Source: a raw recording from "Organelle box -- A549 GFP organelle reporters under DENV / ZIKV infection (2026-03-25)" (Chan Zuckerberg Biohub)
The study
Live A549 human lung adenocarcinoma cells, each well carrying one GFP-tagged organelle marker, were imaged in 3D every 6 h on a spinning-disk confocal in two uninfected wells, a Dengue-virus well and a Zika-virus well. The collection allows organelle markers and cell appearance to be compared across these conditions.

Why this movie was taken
It is one uninfected control field (well B4) of the SLC3A2 set; nobody chose it for what it shows. Left: GFP-tagged SLC3A2, a plasma membrane marker, as a maximum projection that may not span the cells' whole depth, shown with gamma 0.7 and fixed contrast; the brightest parts can saturate. Right: label-free phase of the same field, one plane, reconstructed from brightfield. Scale 0.353 µm per pixel, so each panel is about 210 µm wide. Only 4 frames, at 0, 6, 12 and 18 h after the first; filming began a few hours after virus was added to the infected wells. Cells can move, divide or detach unseen between frames. Bleaching, drift and focus are uncorrected. There is no nuclear or infection channel.

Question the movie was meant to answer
Without virus, how do cell number, shape, arrangement and the SLC3A2 signal compare across 18 h, as a baseline for the infected wells?

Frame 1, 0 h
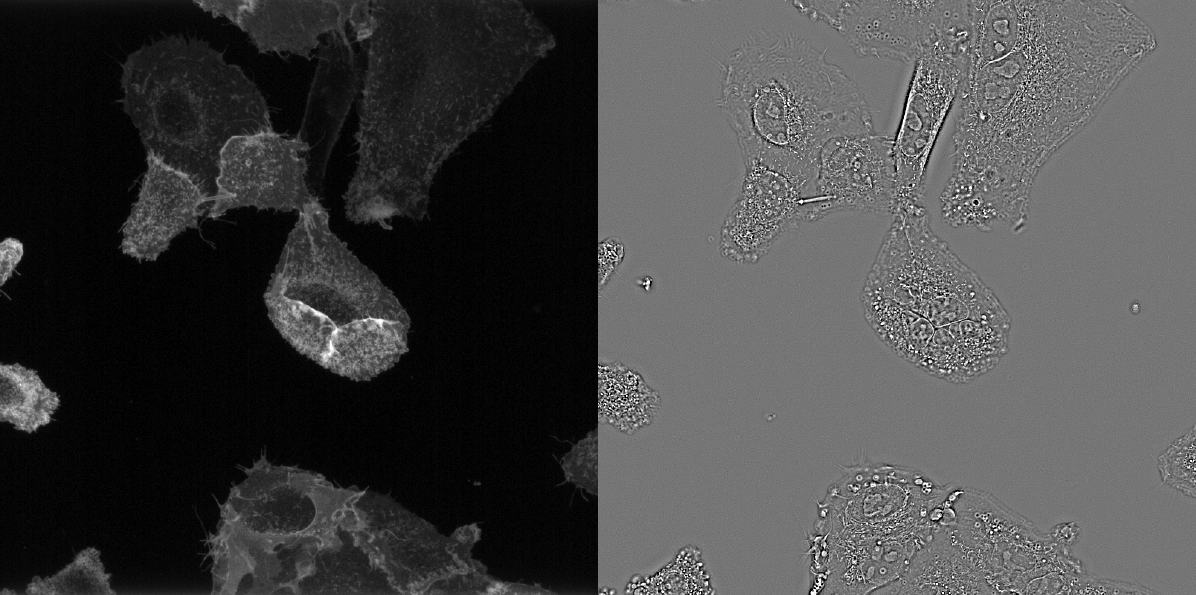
These A549 cells are carcinoma-derived lung epithelial cells that adhere, spread, crawl and divide, forming islands as they meet. Their GFP marker, SLC3A2 (CD98hc), is known to pair with light chains such as LAT1 and xCT, carrying these amino-acid transporters to the plasma membrane, and to bind integrin β subunits, linking nutrient uptake with adhesion [PMC10562705]. Here it mainly outlines the cell surface. The time course will show how much growth, movement and marker change occurs without virus, the baseline for the Dengue and Zika wells.

The culture is now sparse and well attached, with small islands covering about 40% of the substrate and no clearly rounded mitotic cell. SLC3A2 covers the cell surfaces in fine dots and short ridges, probably microvilli and small folds, and labels thin edge protrusions, either filopodia or retraction fibres. It is strongest at the seams within the teardrop-shaped cluster, where apposed or steep membranes add up in projection, so enrichment at contacts is not proven. Compact cells outshine the broad, flat cell, where spreading may thin the membrane signal per area. That cannot explain the spindle-like cell beside it: it is narrow and steep-sided, yet carries only about a quarter of the flat cell's signal, so SLC3A2-GFP expression probably differs between cells. Phase shows nuclei and granular cytoplasm even in dim cells, so weak GFP does not mean poor health.

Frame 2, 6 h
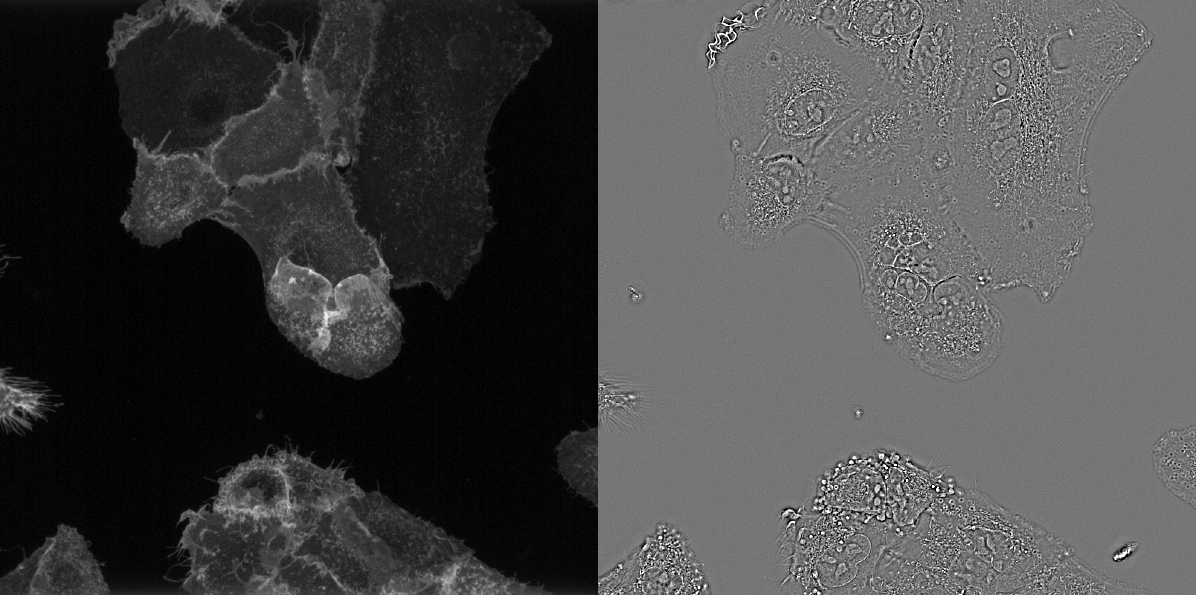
The cells have spread and crawled into one another, joining the upper islands into a nearly continuous sheet, and cell cover has risen from about 39% to 47% of the field. The narrow neck of the teardrop cluster's upper cell has become a broad sheet meeting its neighbours, and the broad flat cell has filled out its tapered end, closing the gap beside it. Actin-driven lamellipodia and new integrin adhesions probably power this spreading. The dim spindle-like cell can no longer be picked out: a broad cell with roughly ten times its SLC3A2 signal now holds its place, so a brighter neighbour has probably replaced or covered it.

SLC3A2 now appears more even and less ridged on several spread cells, as if microvilli and folds were being drawn into flat membrane. Ragged bands mark the new borders, probably overlapping edges. The cluster's two bright cells stay together but have reshaped, their rims now smooth against the spread neighbour. Brushes and stray fibres remain where two compact cells sat at the field's left edge, probably retraction fibres as their bodies moved out of view. At the tip of the lower island, where one spread cell lay, two small domed cells now meet at a straight SLC3A2-rich seam. They may be daughters of an unseen division, though a neighbour could have moved in. Without virus, spreading and movement alone already remodel shape and SLC3A2 texture in 6 h.

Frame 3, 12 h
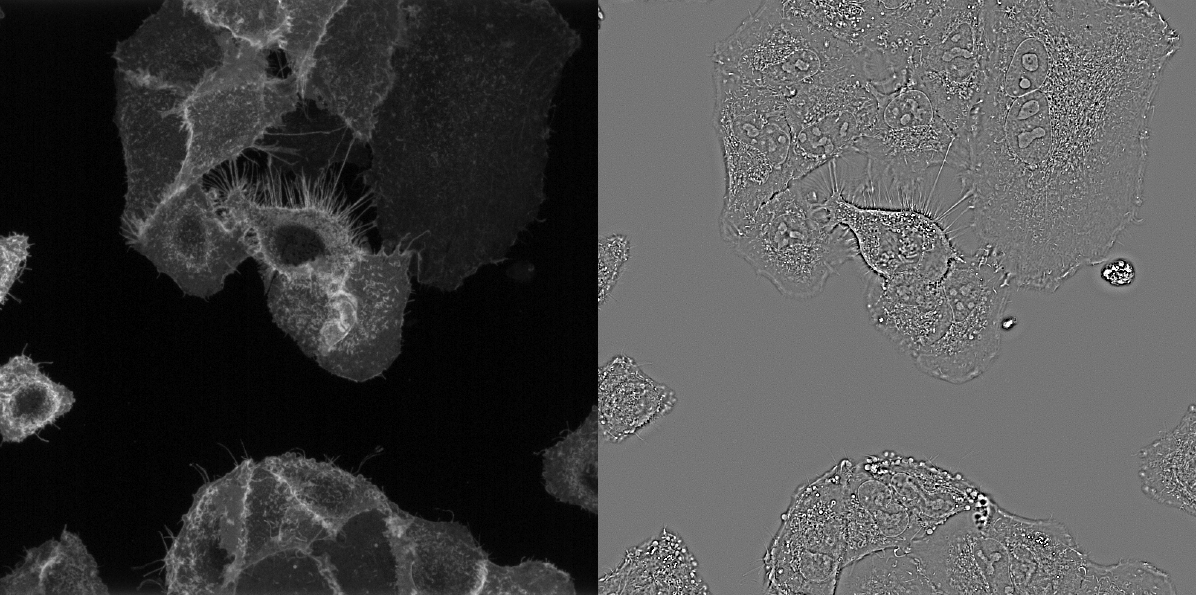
Adhesion and contraction are now pulling against each other: the cell that had spread to join the two bright cells to the upper sheet has drawn back into a compact body. Dense, straight retraction fibres mark its former reach, probably tethered by remaining adhesions while actomyosin shortens the cell; in HeLa cells, partial loss of adhesion is enough to make interphase cells contract and leave such fibres [PMC10165398]. Its phase edge is steep and SLC3A2 is brighter and more textured, consistent with membrane gathering over a smaller area. The dark nuclear region suggests its top rises beyond the imaged depth. No chromosome plate is seen, so mitotic rounding is unproven. A very dim cell with a round nucleus occupies much of the vacated space and shows again through a small gap in the upper sheet, so it probably extends beneath brighter neighbours.

The dim cell on the sheet's left side has given way to two brighter, finely dotted cells; unseen division or neighbour movement could explain this. The largest flat cell appears to contain two nuclei without an SLC3A2 border between them, so it is probably binucleate. In the lower island the two cells at the tip have spread but stay side by side. Compact cells are back at both left-edge places where only fibres remained, probably the same cells re-extending. Overall cover still rises, to about 55%. Uninfected cells can therefore retract sharply too; retraction alone would not indicate infection.

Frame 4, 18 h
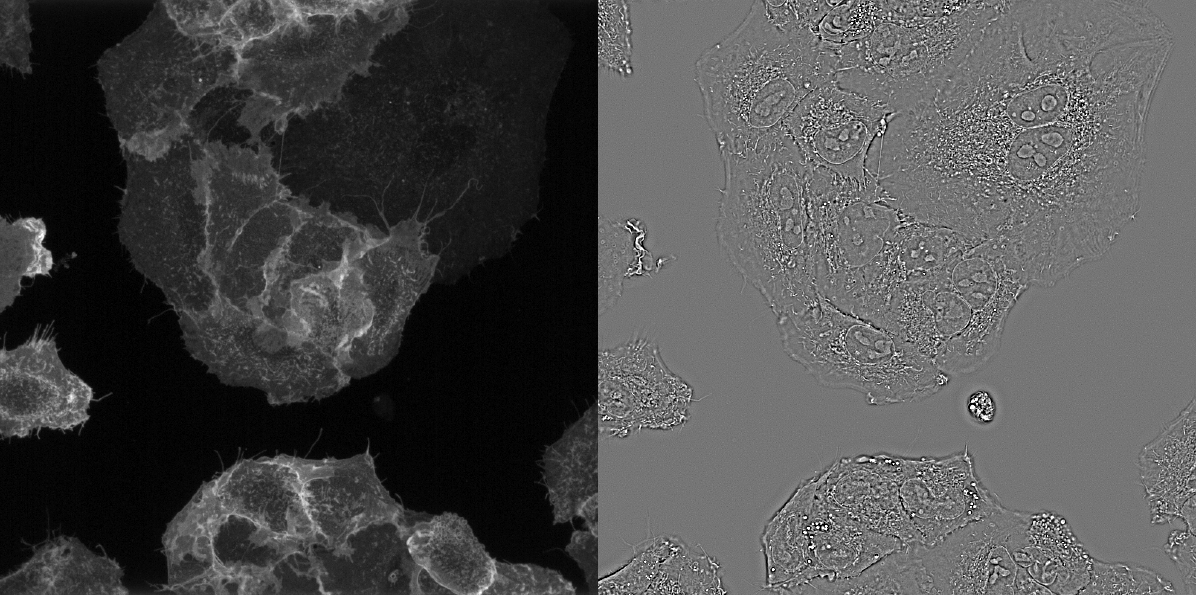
The island has closed its gap: the contracted 12 h cell is no longer compact, its dense retraction fibres are gone, and flattened cells fill the notch around the bright pair. The pair and its surroundings now hold about six nuclei rather than four, while the sheet above holds fewer, so cells from above have probably moved in. The contracted cell most likely re-spread as well, though six hours unseen leaves its identity uncertain. The whole upper island keeps about as many nuclei as before, so rearrangement can explain the closure without division. Cell cover has reached about 62%.

Ragged SLC3A2-rich flaps reach across several borders, where neighbouring lamellae probably overlap and their membranes add in projection. The largest cell still has paired nuclei without a border between them, strengthening the binucleate reading. Its granules now gather around them while SLC3A2 stays dim.

In the lower island, a compact oval cell with a bright SLC3A2 rim stands where a flatter, dotted cell lay at 12 h, so that cell has probably drawn in and thickened. At the left edge, one cell has a smooth body but a bright, folded margin with SLC3A2-positive fragments beyond it, suggesting edge retraction, though ruffling is possible. Over 18 h, uninfected cells thus reshape repeatedly, while cell-to-cell SLC3A2 differences remain large: single-cell brightness or compactness would be weak evidence of infection.

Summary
These uninfected A549 cells form a loose epithelial sheet through competing protrusion, adhesion and contraction. Actin-driven spreading and integrin adhesion probably power this, and SLC3A2 is known from other work to link amino-acid transporters with integrin signalling [PMC10562705]. At 0 h, small islands with compact and spread cells stood apart. By 6 h, the upper islands had joined as cells flattened. By 12 h, one cell had contracted, leaving dense SLC3A2-positive retraction fibres. By 18 h, flat cells filled the gap, probably including that cell and neighbours moving in from the sheet above. In the lower island, two cells stood at the tip from 6 h where one had been, and another cell became compact and bright-rimmed at 18 h. Cell cover rose steadily, from about 39% to 62% of the field.

SLC3A2 stayed at the cell surface throughout. Its texture followed shape: dotted or ridged on compact cells, smoother on many spread ones, strong where edges overlapped or folded. Folded or stacked membrane explains this texture simply, but not every brightness difference: the narrow, steep-sided spindle-like cell at 0 h was among the dimmest, so expression probably also varies between cells. No mitosis was caught, and the upper cells remained mostly attached and cohesive.

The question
Partly answered. Cell number in the upper island rose slightly at most, from roughly nine cells at 0 h to about eleven at 12 and 18 h. Entry across the field edge or unseen division could explain this and the new pair in the lower island, so no growth rate follows. Cover grew by more than half, so spreading and entry of cells at the field edge probably account for much of it. Shape and arrangement are clearer: separate islands at 0 h, joining at 6 h, sharp retraction at 12 h and closure at 18 h. SLC3A2 remained peripheral, with large differences between cells and bright overlaps. Average SLC3A2 signal per covered area did not fall, so no field-wide bleaching is apparent, but focus, depth and changing cell mix still limit intensity trends. One uninfected field shows the range of normal behaviour; comparison with infection needs the other wells.

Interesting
1. The largest cell keeps paired nuclei without an SLC3A2 border between them, evident in phase from 0 h. Failed cytokinesis or fusion could produce this. Binucleation is likely; its cause is unknown. DNA and membrane staining would confirm it, and lineage imaging would reveal its origin.

2. That cell is persistently dim, and only slightly dimmer in the last two frames, by roughly a tenth, while the field as a whole brightened. Spreading may dilute SLC3A2 per area, or expression may be low; the dim yet compact spindle-like cell shows that low expression is plausible. Confidence is high for dimness, low for cause. Whole-cell 3D GFP totals, normalised to membrane dye and compared with antibody-stained endogenous SLC3A2, would separate these.

3. The 12 h retraction appears to reverse by 18 h, suggesting that adhesion sites or fibres might guide re-spreading. In HeLa cells, anchored fibres are thought to guide re-spreading after mitosis, whereas adhesions slip in cells detached during interphase [PMC10165398]. Closure is clear, but the cell's identity and guidance are uncertain. Imaging every few minutes with actin and paxillin markers, with or without mild myosin inhibition, would test whether fibres become new protrusions.

